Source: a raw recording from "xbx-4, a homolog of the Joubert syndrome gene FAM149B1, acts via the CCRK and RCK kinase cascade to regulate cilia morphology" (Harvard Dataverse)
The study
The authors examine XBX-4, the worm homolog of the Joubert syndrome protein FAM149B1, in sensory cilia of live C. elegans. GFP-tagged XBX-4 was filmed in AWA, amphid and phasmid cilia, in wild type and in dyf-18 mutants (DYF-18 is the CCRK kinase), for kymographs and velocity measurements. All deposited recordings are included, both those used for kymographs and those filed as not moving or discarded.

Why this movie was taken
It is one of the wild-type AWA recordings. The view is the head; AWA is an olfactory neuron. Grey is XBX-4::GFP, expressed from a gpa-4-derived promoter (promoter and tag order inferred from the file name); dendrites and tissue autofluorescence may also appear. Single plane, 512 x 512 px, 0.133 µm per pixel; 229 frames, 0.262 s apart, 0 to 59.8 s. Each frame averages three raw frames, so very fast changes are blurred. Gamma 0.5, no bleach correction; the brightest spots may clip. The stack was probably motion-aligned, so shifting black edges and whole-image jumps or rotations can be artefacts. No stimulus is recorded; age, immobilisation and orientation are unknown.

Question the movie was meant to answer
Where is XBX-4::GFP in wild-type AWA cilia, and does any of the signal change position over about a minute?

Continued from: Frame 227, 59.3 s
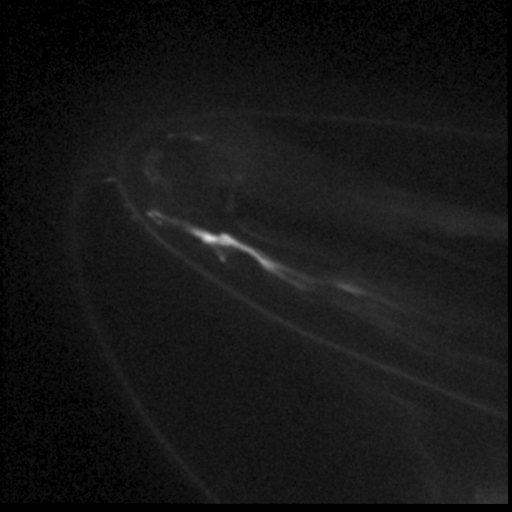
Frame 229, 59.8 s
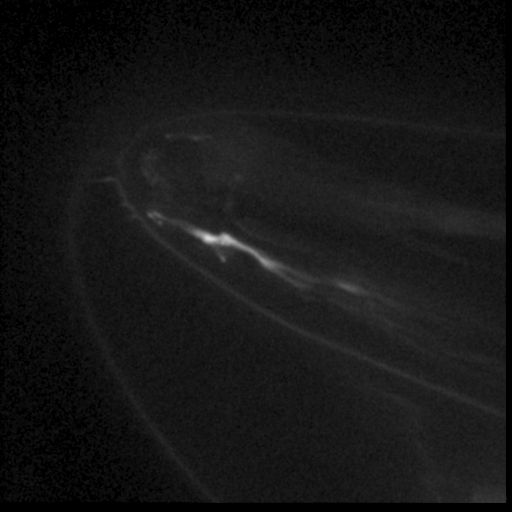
XBX-4 keeps its pattern over the last half second: the paired swellings, knobbed twig and rear density do not rearrange, and no spot runs along a branch. The tissue is what moves. The nose cuticle slips another 0.2 µm forward past the aligned trunk, with the frame border shifting the same way by slightly more, so the bright process is probably still being drawn backward inside the head. The opposite streak now moves with the cuticle, and the paired lines near the nose blur, as tilt would cause. Half a second is too short to add much evidence against transport.

How much of the bright process is cilium remains open. The rear density lies about 16 µm behind the fork, long for an amphid cilium, and in electron microscopy the AWA cilium keeps an ordered middle segment for only about 1.2 µm beyond its transition zone before it branches [PMC3965213]. The posterior part may therefore be distal dendrite, with the base perhaps near the paired swellings, about 8 to 10 µm back, where the twig leaves. A transition-zone marker would settle this. The minute shows a stable arrangement, without distinguishing binding from diffusion.

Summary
AWA neurons smell attractive odours through branched cilia near the nose, which IFT motors build. XBX-4 is the worm homolog of FAM149B1 and regulates the CCRK kinase DYF-18, part of a cascade that shapes cilia [PMC9391949]. Throughout 0 to 59.8 s, XBX-4::GFP filled a bright process behind the nose, densest in paired swellings near a short knobbed twig and again farther back, with weaker signal in an anterior fork, two posterior strands and a separate swelling. None of these peaks migrated. The drop in brightness between 0.0 and 0.3 s affected the whole head, so it was not loss of protein. A slower fading, mostly at 20 to 25 s, left the paired swellings at about 60% and the rear density at under half of their early brightness by the end; defocus plus bleaching is the likeliest cause. The tissue did move: the process was probably drawn backward inside the head at about 9 to 10.5 s, 20 to 22 s and 59 s, and eased forward at 32 to 34 s. Each withdrawal dimmed the stretch behind the fork; in the first, the rear density and strands then brightened, as tilt would cause. The pattern fits retention, or diffusion within an uneven compartment.

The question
The movie answers partly. XBX-4 is clearly not confined to one basal spot: it extends along the bright process to the forked tip and into the twig (0.0, 13.9 and 59.8 s). How much of this is cilium is uncertain, because the rear density lies about 16 µm behind the fork and may belong to the dendrite. The peaks keep their positions for a minute, and position plotted against time over every frame shows no travelling signal. Steady trains near 1 µm/s carrying about a twentieth of the local brightness should have been visible in the trunk; weaker or rapidly diffusing protein is not excluded. In one dyf-18 recording of the same reporter, moving peaks of roughly 8% of local brightness run at about 0.65 µm/s or faster, so the method can show XBX-4 movement. One recording of each cannot establish a genotype difference. The shifts near the nose at 22.3, 33.8 and 59.8 s are better explained by head movement.

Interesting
First, the forked tip kept its place along the trunk while the nose cuticle slid past by 1.2 to 1.5 µm (about 18 to 22 s), yet it swung sideways by about 0.5 µm together with the cuticle beside it. AWA branches lie within processes of the amphid sheath glia [PMC3965213], so the ending may be held laterally but free to slide. I am fairly sure of the sliding, not of its cause; imaging labelled glia, cuticle and AWA together, with and without paralysis, would test it.

Second, the knobbed twig leaves beside the densest XBX-4. It could be a ciliary branch or an outgrowth of periciliary membrane; such outgrowths form at the AWA cilium base when IFT is lost for long [PMC11593760]. The twig is clear, its identity a guess; transition-zone, tubulin and membrane markers would decide.

Third, one of two faint lines near the nose met the fork repeatedly (0 to 8, 18 to 20 and near 44 s), whenever the tip was in focus. It is probably a distal AWA branch entering a neighbouring lip; a z-stack with a membrane marker would confirm it.

Fourth, two strands lie behind the trunk, and the rear swelling seems bridged to one. They could be AWA dendrite and a neighbour, perhaps ASI, where the full gpa-4 promoter is active [PMC8377519]. Confidence is low; z-stacks with cell-specific markers, plus FRAP of the swelling, would test identity and exchange.

